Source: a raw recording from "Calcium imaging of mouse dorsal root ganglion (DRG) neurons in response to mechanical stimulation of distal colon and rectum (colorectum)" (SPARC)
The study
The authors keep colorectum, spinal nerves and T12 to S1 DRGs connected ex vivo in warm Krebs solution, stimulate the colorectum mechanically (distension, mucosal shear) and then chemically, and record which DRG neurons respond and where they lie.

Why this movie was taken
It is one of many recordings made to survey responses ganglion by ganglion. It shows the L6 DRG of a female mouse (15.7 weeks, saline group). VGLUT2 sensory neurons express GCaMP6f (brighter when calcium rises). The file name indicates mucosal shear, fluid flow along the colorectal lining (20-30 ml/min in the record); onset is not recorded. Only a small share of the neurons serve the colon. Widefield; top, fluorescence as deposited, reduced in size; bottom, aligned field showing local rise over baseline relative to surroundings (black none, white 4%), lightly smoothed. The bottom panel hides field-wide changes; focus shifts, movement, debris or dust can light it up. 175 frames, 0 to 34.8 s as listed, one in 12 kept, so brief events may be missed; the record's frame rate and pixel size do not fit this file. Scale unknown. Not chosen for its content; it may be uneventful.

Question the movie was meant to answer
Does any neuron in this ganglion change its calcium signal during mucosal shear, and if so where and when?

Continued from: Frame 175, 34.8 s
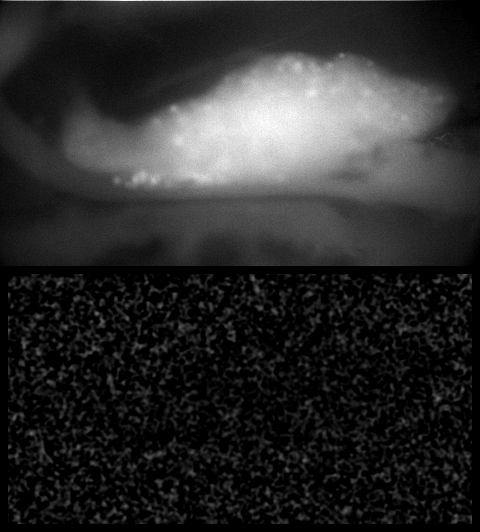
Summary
VGLUT2 sensory neurons of the L6 ganglion can carry signals from colorectal endings to the spinal cord. In such neurons generally, spikes that invade the soma open calcium channels, and GCaMP6f brightens until buffering and extrusion remove the calcium, within 1 to 2 s in these somata [PMC6513768]. Here most visible somata stayed at baseline while a few scattered cells became active. A neuron just inside the upper margin raised its calcium from 5.4 s to about 12 s and fired three weaker bouts near 16.8, 20.2 and 27 s. A weaker source interior to it was active from about 8.4 to 11.8 s, and another, closer to the margin, rose faintly from about 11 to 25 s. A small soma on the upper margin was raised from 10.4 s to about 26 s, with a deep dip at 11.8 s. A neuron at the outer end of the lower-edge cluster showed two bouts between 22.6 and 28 s, and one near the tapered tip was raised from about 23 to 28 s. All were close to noise by about 29 s. In raw fluorescence the four strongest sites rose about 8 to 15% over their surroundings, against 1 to 3% in most other somata. The whole ganglion shifted abruptly at about 5.4 s and back from 27.2 s, probably as flow started and stopped.

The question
Largely yes for whether, where and when. Neurons change their calcium signal inside the upper margin (compare 0.0 with 7.8 s), on the upper margin (16.8 s), and at the lower-edge cluster and near the tip (23.8 s). Their rises grow and fade while the ganglion holds still, so movement does not explain them. Whether shear caused them is probable for some but unproven. The first neuron starts within about 0.2 s of the ganglion's shift and the last two clear signals fall as it shifts back; three other shear recordings of this ganglion shift at similar times, whereas one T12 recording from another mouse does not. Against this, the other onsets are 5 to 18 s late, flow was not recorded, and traction on the nerve could fire axons directly. Some cells in this ganglion are active before any such shift in other recordings, including one at the lower-edge site, so spontaneous firing occurs. The site near the tip, however, is also active only after the early shift in a shear and a distension recording at another depth. Colonic identity is untested, deep cells and brief events could be missed, and durations depend on an uncertain frame rate.

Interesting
1. The small upper-margin soma stays raised for about 16 s, with peaks about every 1 to 1.6 s that follow neither tissue position nor overall sharpness. Steady low-rate firing with overlapping transients is the likeliest cause; slow clearance or store release could add to it. I am confident of the rise and moderately so of the firing. Nerve recording during imaging, then blocking spikes or store release, would tell.

2. Three adjacent sources inside the upper margin overlap in time but start and stop separately, so they are probably different neurons. Coupling through satellite glia seems unlikely to link them: dye coupling to glia around neighbouring neurons was found in 3 to 23% of neurons in mice of 8 months or more but in none of 148 at 3 months [PMC9916822], and this mouse is under 4 months old. My confidence is moderate. Confocal imaging with and without a gap-junction blocker would test it.

3. The quiet follows the ganglion's return shift within about 2 s and lasts to the end. Flow stopping explains this well, but adaptation or chance could contribute. I am sure of the quiet and fairly confident of the link. Repeated, time-stamped shear trials with no-flow controls and a calcium-insensitive reference label would settle it.

